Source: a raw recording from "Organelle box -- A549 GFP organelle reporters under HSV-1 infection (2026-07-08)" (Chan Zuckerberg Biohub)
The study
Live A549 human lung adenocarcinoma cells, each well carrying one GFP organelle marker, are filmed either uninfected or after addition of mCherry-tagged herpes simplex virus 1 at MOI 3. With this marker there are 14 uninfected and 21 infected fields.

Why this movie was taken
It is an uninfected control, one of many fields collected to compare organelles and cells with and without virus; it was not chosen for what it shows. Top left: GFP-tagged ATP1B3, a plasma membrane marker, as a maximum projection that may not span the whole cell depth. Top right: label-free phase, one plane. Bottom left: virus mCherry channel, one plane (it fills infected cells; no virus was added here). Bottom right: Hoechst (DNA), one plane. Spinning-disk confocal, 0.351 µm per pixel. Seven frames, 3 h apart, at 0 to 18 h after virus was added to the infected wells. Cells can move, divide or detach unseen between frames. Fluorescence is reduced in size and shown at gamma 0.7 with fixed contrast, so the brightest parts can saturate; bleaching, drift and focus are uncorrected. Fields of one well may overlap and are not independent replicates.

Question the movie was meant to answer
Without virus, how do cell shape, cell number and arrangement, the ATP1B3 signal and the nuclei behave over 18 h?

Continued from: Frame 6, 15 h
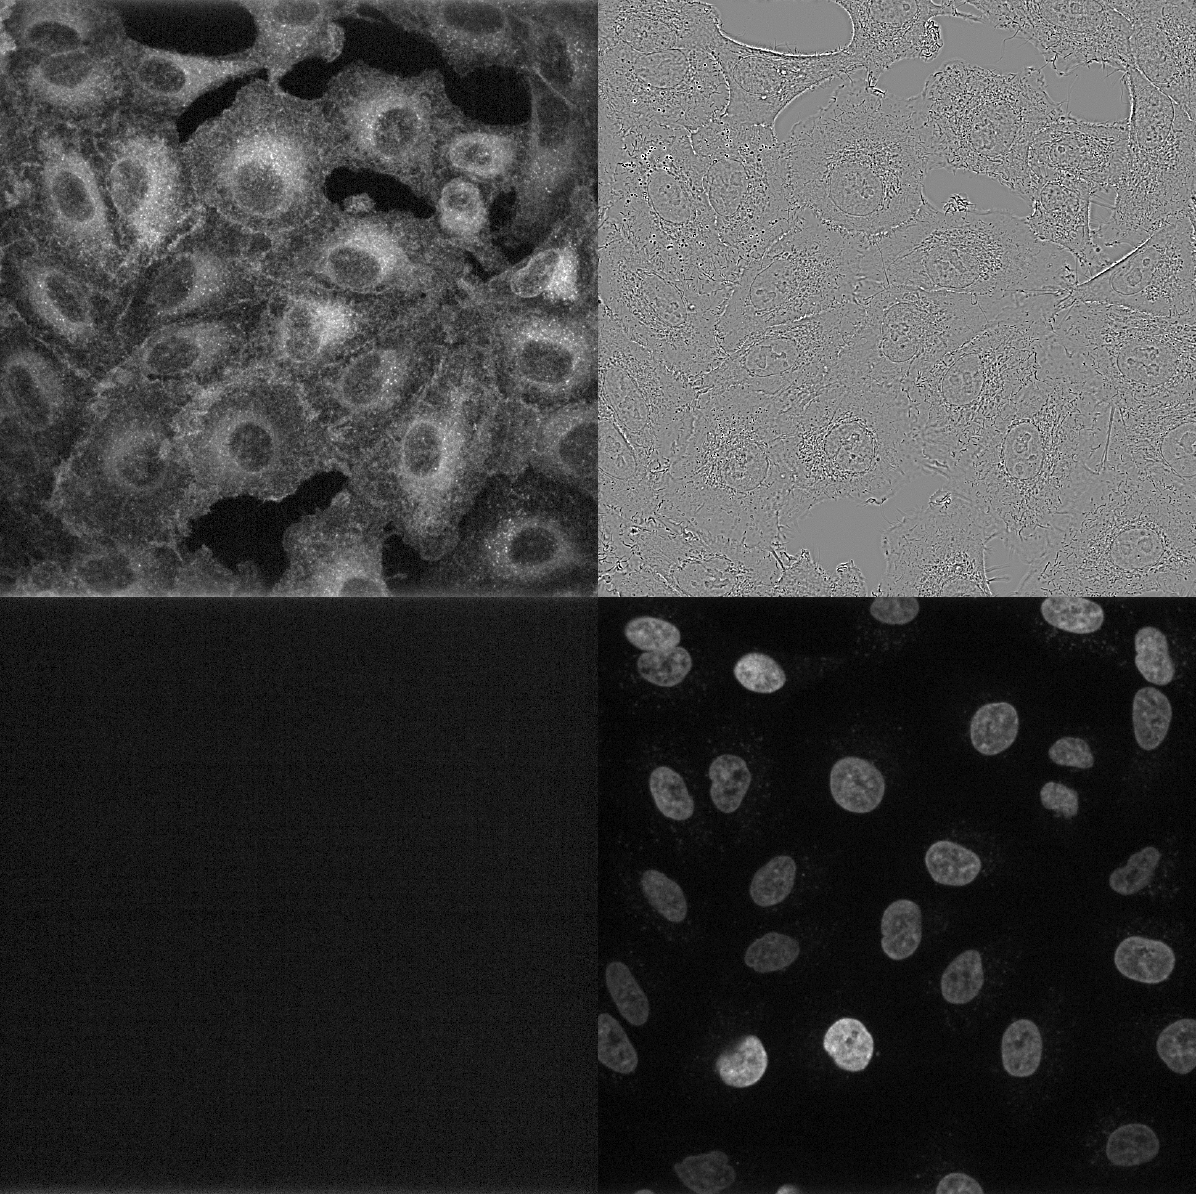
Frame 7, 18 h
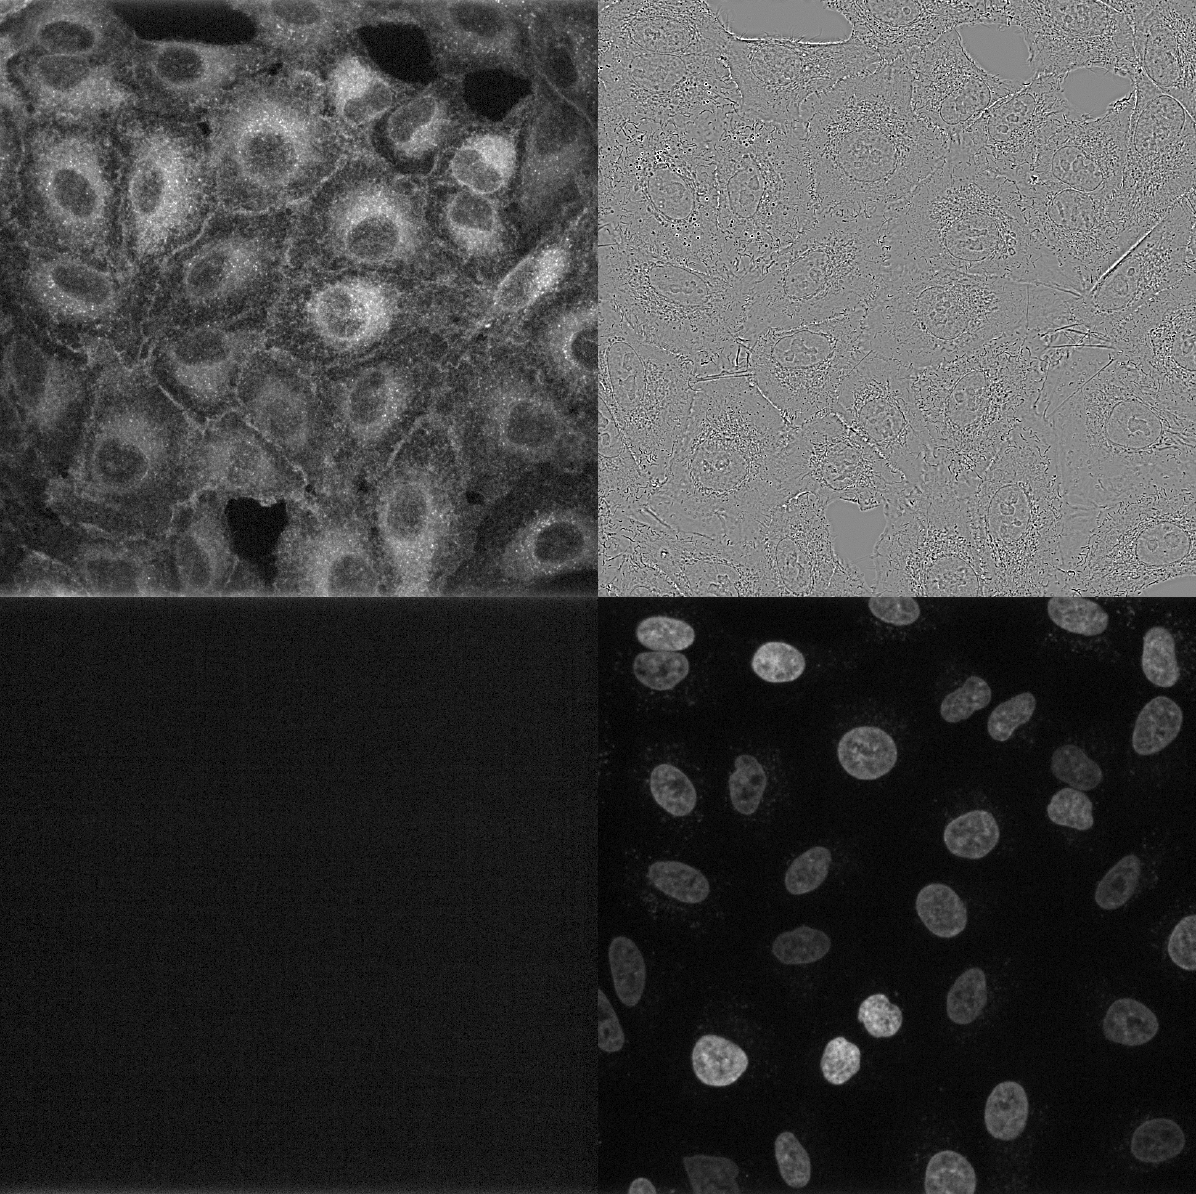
The culture is nearing confluence, with division and spreading filling the sheet together. In the lower island, one bright nucleus has been replaced by two small, granular ones, with an ATP1B3-lined contact between their cells; they are very likely sisters from a division missed between frames. A second probable pair lies by the upper gaps, where two slim, indented nuclei replace one large oval.

The suspected 15 h sisters have flattened and their nuclei have enlarged, which supports that reading. Their strong ATP1B3 has resolved into juxtanuclear pools on opposite sides of the pair, probably Golgi or recycling compartments re-forming after mitosis.

Neighbours have sealed the central hole and the sliver, while a cell entering from below has narrowed the lower gap. The strong-pool cell at the right has stretched into a spindle, probably under tension. About 34 nuclei are visible, up from about 25 at 0 h, partly through immigration. Without virus, mCherry stays at background and no widespread rounding or loss appears.

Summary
These A549 cells form a loosely cohesive, proliferating epithelium. Edge cells crawl into bare substrate, contacts break and reseal, and dividing cells round up and re-spread. At 0 h, about 25 nuclei lay in separated patches, with ATP1B3 outlining contacts and ruffled edges. By 3 h two islands were joining, while a bridging cell let go and contracted, then re-spread by 6 h. A rounded cell with compact DNA hung on retraction fibres at 3 h and was flat again by 6 h. A nucleus with the look of prophase at 6 h was replaced by two by 9 h, when another cell was in late anaphase with an advanced furrow; its probable daughters were flat and well apart by 12 h. Further divisions were inferred from paired small nuclei at 12, 15 and 18 h. The tapered cell became a broad sheet by 15 h, while spreading, division and immigration filled gaps. By 18 h about 34 nuclei occupied a nearly continuous sheet. ATP1B3 dimmed throughout, most at contacts, leaving juxtanuclear pools easier to see. Pump activity itself was not measured.

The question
Partly answered. Without virus, cells flattened, moved and joined into a near-confluent sheet, with cell cover rising steadily from about 64% to 96% of the field. Visible nuclei rose from about 25 to 34, but cells crossed the field edges, so this is not a division rate. The 9 h anaphase is unequivocal; the other sister pairs are inferred across 3 h gaps, but each pair carried roughly its mother's in-plane Hoechst signal (1.0–1.3 times). Interphase nuclei stayed mostly smooth ovals and their median area grew from about 180 to 227 µm², in keeping with flattening. Rounding was local, mitotic or reversible, and I saw no widespread loss. ATP1B3 fell by about a third both around nuclei and 9–16 µm away, and by nearly half in its sharpest contact-like features. The near-to-far ratio fell from 1.5 to 1.3 by 9 h and was 1.6 at 18 h, so lasting movement toward the nucleus is not shown; depth, focus and bleaching leave the cause open. mCherry stayed at background. Three other control fields, from this well and another, also filled in and gained nuclei, but fields of a well are not independent and one movie cannot establish a virus effect.

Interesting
1. Two lower-island nuclei stay unusually Hoechst-bright from 0 h; one is apparently replaced by two bright sisters at 18 h. The mother carried about three times the median in-plane signal, and so did each new sister, more than the twofold range that replication gives. Low dye efflux (ABCG2 levels vary among A549 cells, PMC5113006) or higher ploidy therefore fits better than cell-cycle stage. Three upper-right nuclei were as bright at 0 h but dimmed more. Persistence is fairly sure, cause uncertain. Test with integrated three-dimensional Hoechst intensity, an ABCG2 inhibitor, and DNA content in fixed cells.

2. ATP1B3 loses its bright contacts and edges as the sheet fills, while juxtanuclear pools remain. Flattening may thin the membrane seen edge-on, bleaching may dim everything, or pump-subunit delivery may change. The loss at contacts is moderately sure and also occurs in other control fields; a density effect on trafficking is weak, because the near-to-far ratio rose in two of three other controls but fell in the densest. Test with full-depth stacks, surface versus total labelling, Golgi and endosome markers, and matched sparse and dense cultures.

3. The bridging cell's nucleus has a side bud at 0 h, is bean-shaped at 3 h, pinched into two lobes at 6 h and only waisted at 9 h. Its shape is changeable, but it was already lobed before the 6 h stretch, so squeezing and a weak or irregular lamina are both possible. Moderately sure of the shapes; tracking across the gap and the single plane are concerns. Test with frequent three-dimensional imaging of lamin and actin, plus myosin inhibition.

